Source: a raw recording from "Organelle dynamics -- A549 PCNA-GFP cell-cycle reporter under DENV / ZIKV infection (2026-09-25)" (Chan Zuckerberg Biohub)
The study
A549 human lung adenocarcinoma cells with endogenously tagged PCNA-GFP, a cell-cycle reporter that marks DNA replication foci in S phase, were left uninfected (well C2) or infected with Dengue (C3) or Zika virus (C4), both at MOI 5. Cells were seeded at 70,000 per well and filmed live on the mantis correlative label-free and light-sheet microscope. The collection has 33 fields per condition.

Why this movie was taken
It is one of the Zika fields, recorded so that nuclear signal, cell cycle and cell shape can be compared across conditions; it was not chosen for what it shows. Left: PCNA fluorescence (white), a projection that may not span the full cell depth, shown at gamma 0.55 with fixed contrast; the brightest parts can saturate. Right: label-free phase of the same field, one plane. No channel reports which cells are infected. There are 91 frames, 30 min apart, from 3 h to 48 h after infection, at 0.227 µm per pixel. Bleaching, drift and focus are uncorrected. Fields of one well can overlap, so they are not independent replicates.

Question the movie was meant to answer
Do PCNA signal, cell-cycle behaviour and cell morphology change over time in a Zika-exposed culture, and if so, when and in which cells?

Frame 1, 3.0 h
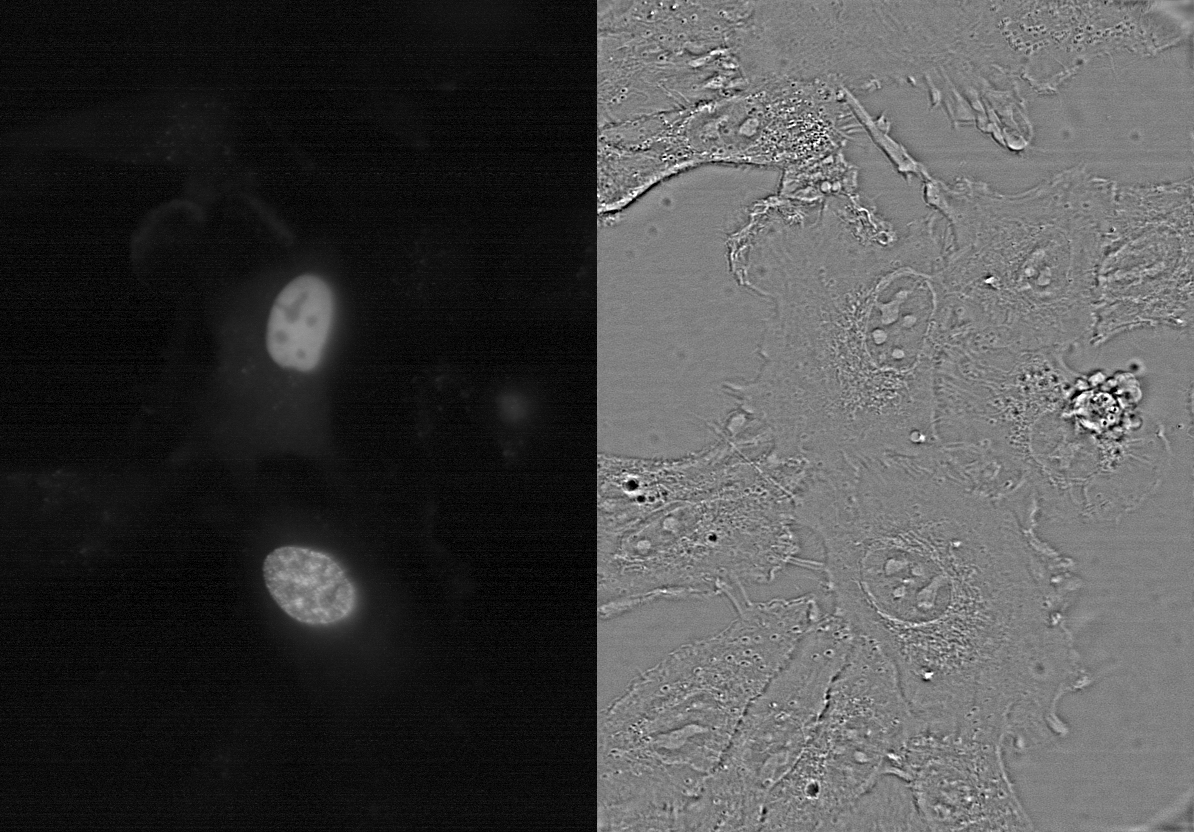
These A549 lung carcinoma cells carry GFP on their own PCNA, the sliding clamp that holds DNA polymerases on the template. In G1 and G2 PCNA is mostly free in the nucleoplasm and kept out of nucleoli. In S phase it loads at replication sites, and the foci change pattern as early- and then late-replicating DNA is copied. Zika replicates in the cytoplasm on remodelled ER, so any effect on the cell cycle would probably be indirect, through stress, interferon or DNA-damage signalling; in neural progenitors infection causes DNA double-strand breaks (PMC9606669). At 3 h, entry and first translation are probably under way, but nothing here shows which cells are infected.

Two neighbouring cells are at different cycle stages. The lower nucleus is replicating: PCNA forms a clumped mesh through the interior and a line of foci along the rim, suggesting mid S rather than its start. The upper nucleus holds smooth PCNA with dark gaps matching the nucleoli seen in phase, so it is in G1 or G2; only its next step will tell which. Most other cells have clear nuclei but almost no signal, probably because they lack the tag or express little PCNA. The cells are flat and spread, with ruffled or fibrous edges and granular perinuclear cytoplasm. One compact, blebbed body beside a spread cell is probably a dying cell, too early to blame confidently on Zika.

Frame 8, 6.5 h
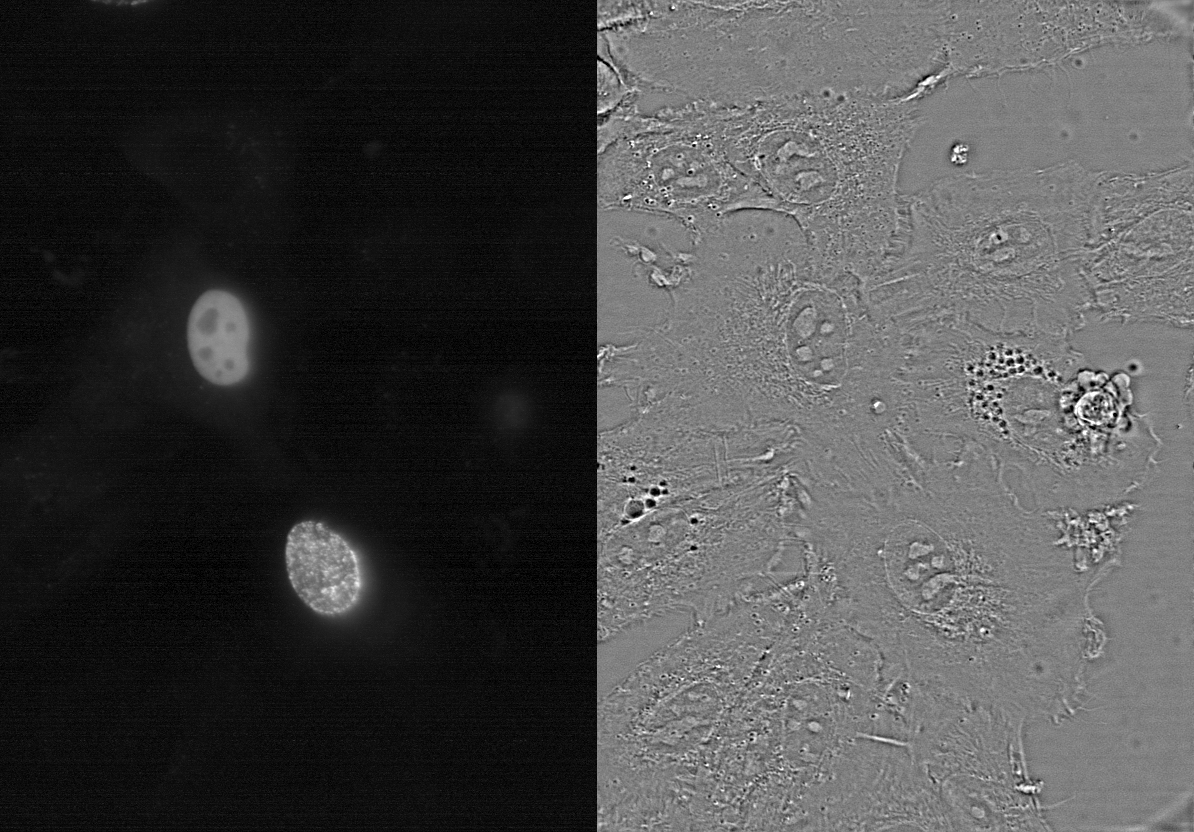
The lower cell is still copying its DNA and moving through S phase. Its PCNA, at first a blotchy mesh, resolves from about 5 h into sharper, brighter puncta, many along the nuclear rim and some apparently around the nucleoli. This fits a shift from mid toward late S, as forks finish open chromatin and reach peripheral and perinucleolar DNA. At 4 h this nucleus alone dims and recovers within half an hour, so it probably slipped briefly out of the imaged depth. Replication is evidently not blocked. The upper cell stays smooth with clear nucleoli for 3.5 h, so it has not entered S and remains in G1 or G2.

That upper cell is migrating, its nucleus advancing about 18 µm behind a ruffling front. Beside the persistent blebbed body, a flat cell accumulates and enlarges dark round droplets around its nucleus. These could be lipid droplets or vacuoles; phase alone cannot say. Zika can cause vacuolation in other cells (PMC7697661), but this early, and with only one or two cells affected, metabolic stress or uptake of debris is as plausible.

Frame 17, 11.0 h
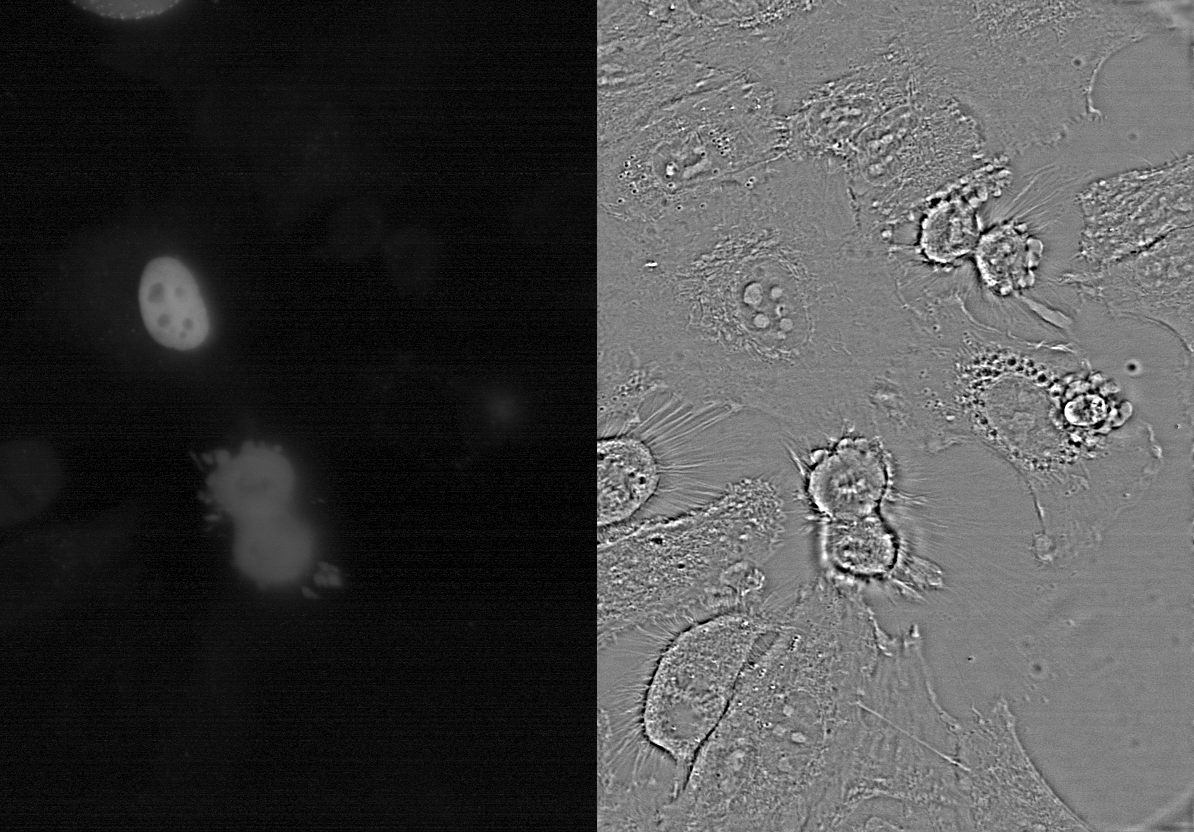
The lower cell finishes replicating and divides. Between 7 and 8.5 h its PCNA gathers into coarse, bright clusters, a late-S pattern as the last heterochromatin is copied. By 9 h most clamps have unloaded, leaving smooth PCNA, dark nucleoli and one bright spot beside a nucleolus that lasts until 10 h, perhaps a last replication site. It therefore entered S well before filming. G2 lasts only 1–2 h. By 10.5 h the envelope has broken down and PCNA fills a spindle-shaped cell, which has not rounded fully; by 11 h PCNA is diluted through two joined, blebbing daughters in cytokinesis.

Other cells divide too: two produce daughter pairs by 9.5 h and another pair is separating at 11 h, while cells at the left edge and lower left round or contract on retraction fibres, probably for mitosis. This argues against a culture-wide cycle block, though infection status is unknown. The upper nucleus stays smooth for 8 h, favouring G1, although prolonged G2 remains possible.

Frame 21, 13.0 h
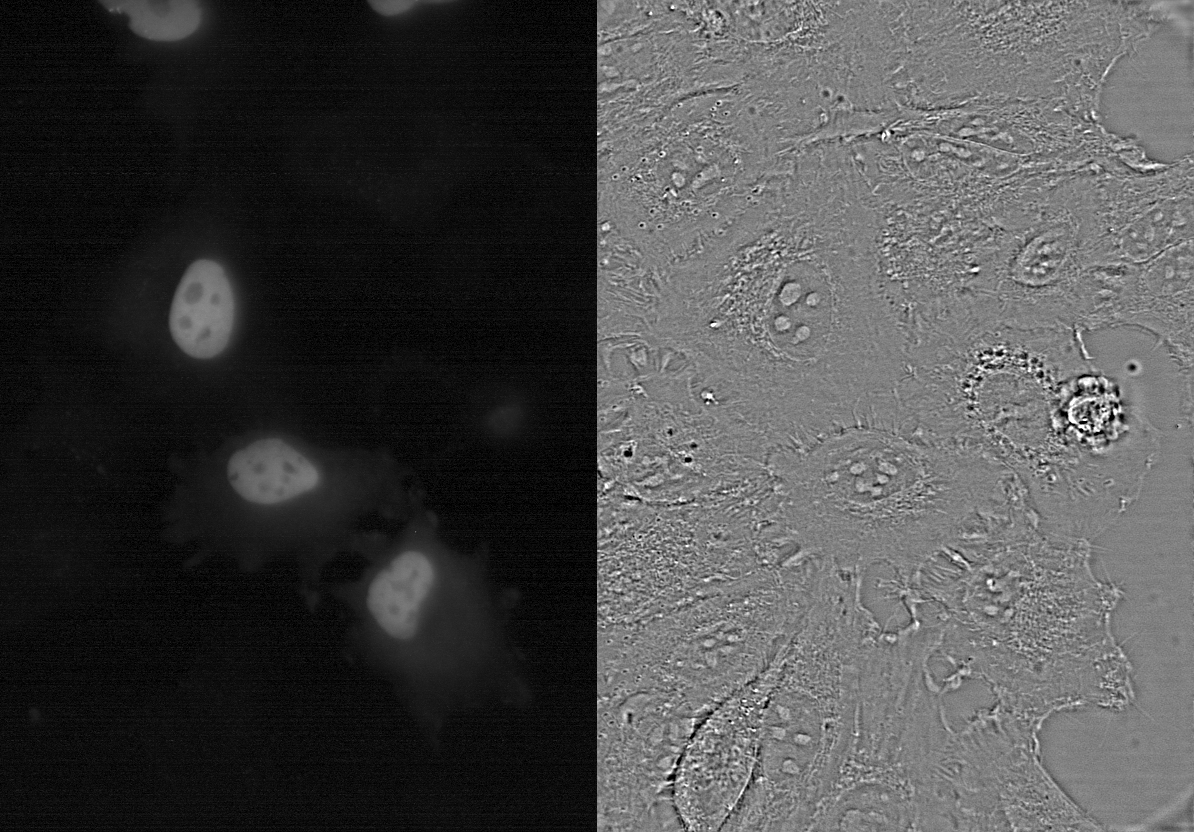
The two daughters leave mitosis and settle into G1. By 11.5 h each has rebuilt a nucleus, with PCNA already enriched inside it, which requires a closed envelope and working nuclear import. Over the next 90 minutes the nuclei brighten and enlarge while the cytoplasmic haze fades but persists, so import is fast at first and then slower. Dark gaps in PCNA sharpen into several small nucleoli, matched in phase, as ribosomal gene activity presumably resumes. The daughters re-adhere and flatten within half an hour, then drift apart.

The unlabelled pair nearby also spreads and regains visible nuclei, so both divisions end normally. At lower left the cell that contracted at 11 h is flat again by 11.5 h, and by 12 h a new border appears to separate two flat cells, so it probably divided. A neighbouring cell contracts at 13 h into the same spindle shape the labelled cell took just before cytokinesis, so it is probably entering mitosis.

The upper cell stays smooth, now for 10 h, and two of its nucleoli seem to fuse. At the top edge another nucleus is finishing S phase: it holds a few large, bright foci at 12–12.5 h, only a last cluster at its rim at 13 h, and smooth PCNA elsewhere. It should now be in G2, although it is partly out of view.

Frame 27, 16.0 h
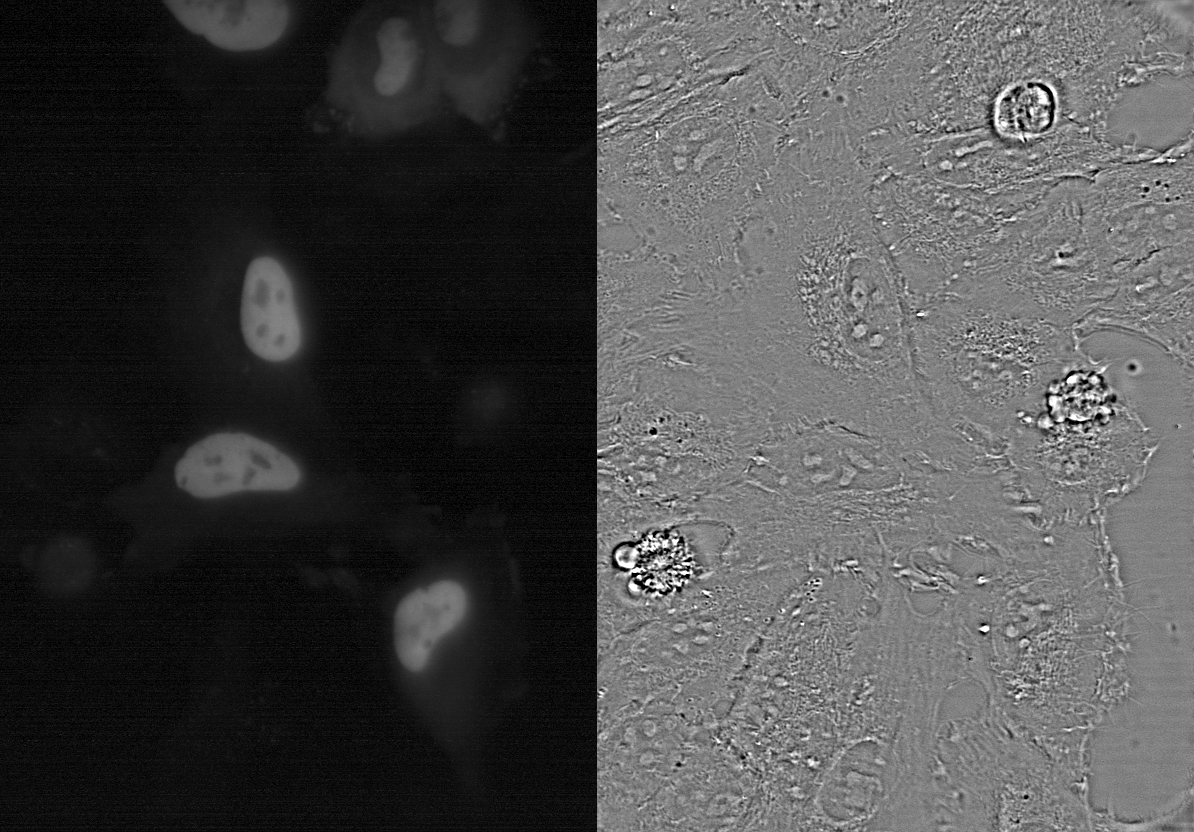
The culture is now both dividing and dying. At the top edge, a labelled cell with smooth PCNA until 14 h rounds up, losing its compact nuclear signal as the envelope breaks down. By 15.5 h it is two blebbing daughters, and by 16 h both are re-importing PCNA. At lower left the cell that contracted at 13 h is in cytokinesis at 13.5 h, and its two halves are flat by 14 h. The droplet-ringed cell also appears to divide: it is two-lobed at 14.5 h and spread as two granular cells by 15 h. Its droplets therefore did not signal imminent death, which weakens the vacuolation concern.

Two other cells collapse. A thin, spindle-shaped cell near the top blebs at 14 h and is a compact cluster by 14.5 h; a cell at the lower left becomes blebbed within half an hour at 15 h, with only dim, diffuse signal. This resembles apoptosis, perhaps Zika-induced, but cells without visible infection status cannot settle that.

The 11 h daughters remain in G1, their nuclei enlarging or elongating as residual cytoplasmic PCNA fades. The upper migrating cell stays smooth, as does the other top-edge nucleus, which lost its foci at 13 h.

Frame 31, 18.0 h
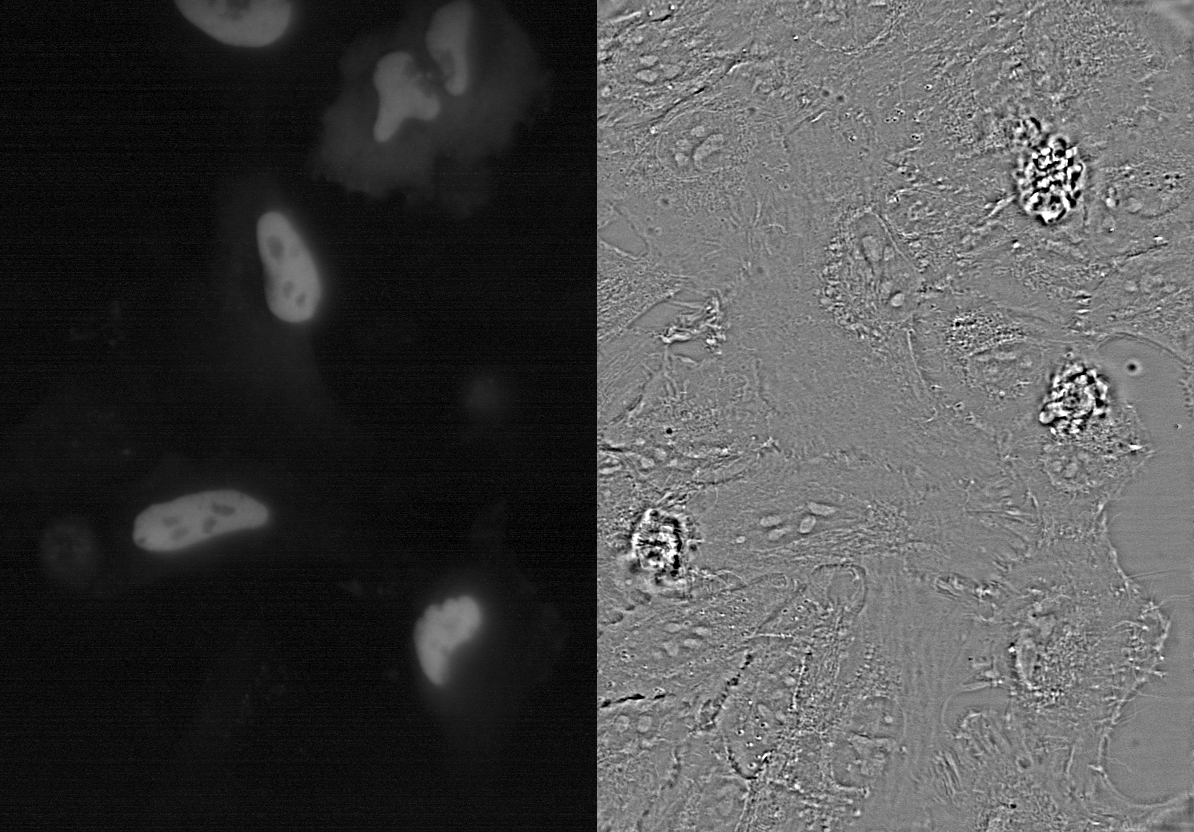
No labelled nucleus is clearly replicating. Of the three smooth nuclei in the centre, the upper belongs to the original migrating cell, now smooth for 15 h, and the two below are the 11 h daughters, still in G1 seven hours after division. The upper daughter's bean-shaped nucleus shifts and stretches, drawing out a tip that blunts by 18 h. This is probably reversible pulling or squeezing as its cell moves.

The newer daughters near the top go on importing PCNA, their nuclei enlarging and brightening while the cells spread. Both nuclei are lobed and cytoplasmic haze remains, so post-mitotic reassembly may be incomplete. The other 11 h daughter's nucleus, at the lower right, becomes increasingly scalloped without fragmenting. In other cells Zika's replication compartment assembles at the nuclear edge and reorganises microtubules around itself (PMC13517270), which could press on a nucleus; here, ordinary mechanical crowding or early injury is equally possible.

Death advances nearby: a smooth, rounded body near the top becomes a blebbed cluster by 17 h without forming daughters. It may be a remnant of the 14 h collapse or another dying cell. The lower-left body loses its large blebs and shrinks, consistent with late apoptosis.

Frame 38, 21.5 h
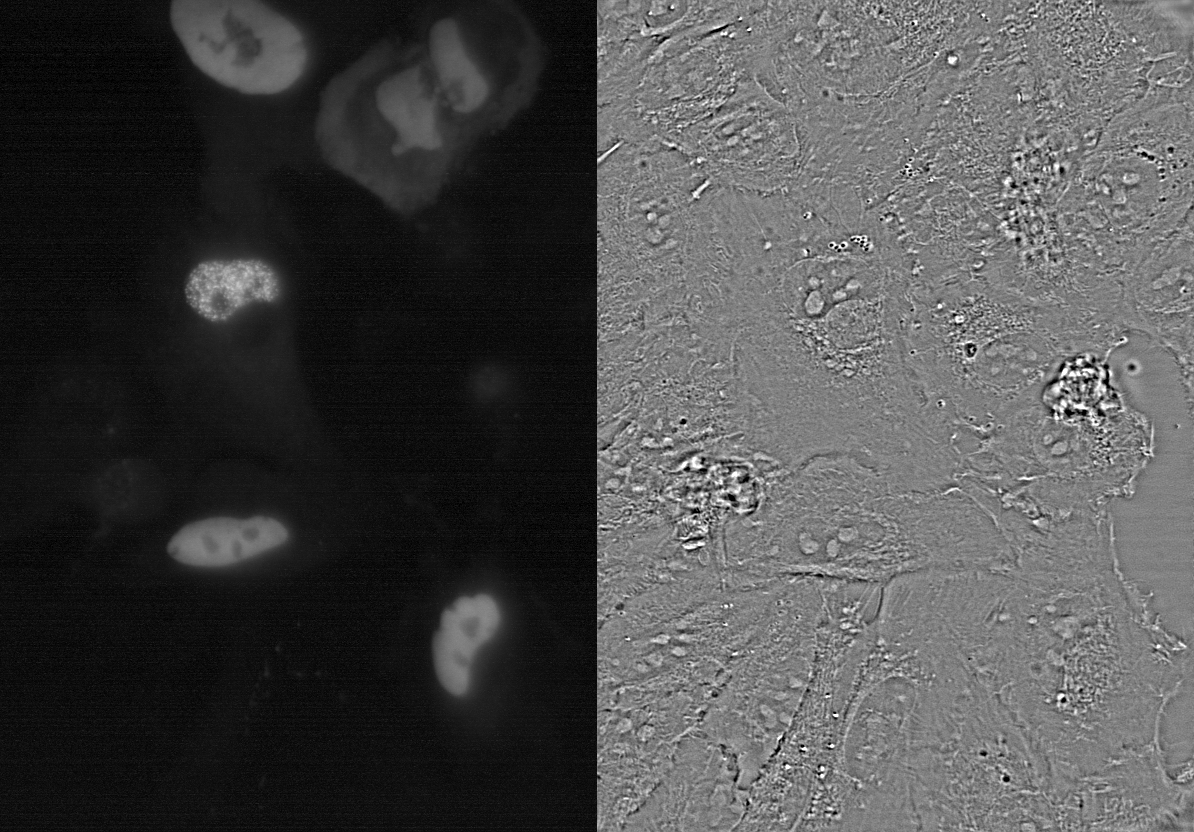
The original central cell crosses into S phase. Its PCNA is still diffuse at 20 h, but many small foci appear by 20.5 h and become denser and brighter by 21 h, as clamps load at newly fired early origins. Its smooth phase was therefore G1. It can be followed without a break from 3 h, so that G1 lasted at least 17 h and is not one of the 11 h divisions' daughters. Both of those daughters, below it, are still smooth 10 h after division.

The nucleus also becomes kidney-shaped, folding around a rounded, PCNA-poor patch of granular perinuclear cytoplasm. In other cells, Zika's remodelled ER assembles beside the nucleus around the centrosome (PMC13517270). Here, a normal organelle cluster around the centrosome could look the same.

The two newer nuclei near the top remain lobed within one continuous cytoplasmic haze nearly 6 h after division. Cytokinesis may have failed or reversed, and import or nuclear sealing may be defective, although overlapping sisters remain possible. The scalloped nucleus stays intact.

Two dying bodies disperse into loose granular remnants, probably secondary lysis or clearance by neighbours.

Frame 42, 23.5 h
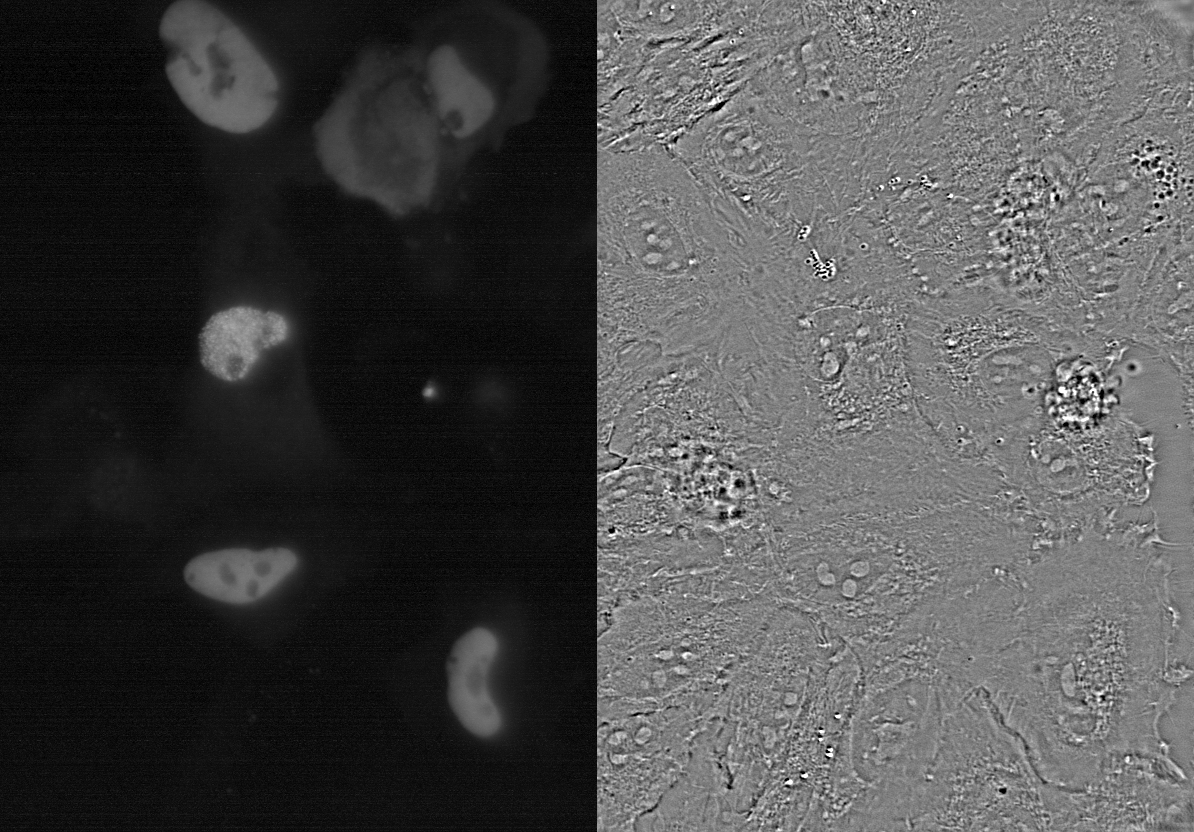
One of the two lobed, post-mitotic nuclei near the top abruptly stops confining PCNA. It begins to dim at 21.5 h, and by 22 h its signal has halved while the cytoplasm brightens; PCNA then stays spread through the whole cell to 23.5 h. The cell remains flat, so mitotic envelope breakdown is unlikely. Rupture of a poorly sealed envelope or failed import is more plausible. In other work, flavivirus proteases damage nuclear pores, but that is only a guess here. Its neighbour retains nuclear PCNA and has dimmer cytoplasm, so they are probably separate, overlapping cells, which weakens my failed-cytokinesis suggestion.

The nucleus at the top edge that finished S phase at 13 h is now nearly all in view. It is smooth and very large, over 440 µm² against about 260 µm² for the central cell in G1, so it has probably doubled its DNA and is still in G2 after more than 10 h. Uninfected cells in this experiment reached mitosis about 2.5–6.5 h after their foci vanished, so its mitotic entry is late.

The central cell continues replicating, its dense fine foci still fitting early S about 3 h after entry. The smooth nucleus below it shows no foci.

The scalloped nucleus smooths into a crescent around granular perinuclear cytoplasm. That argues against progressive fragmentation and fits reversible deformation by an organelle cluster, whether normal or virus-remodelled.

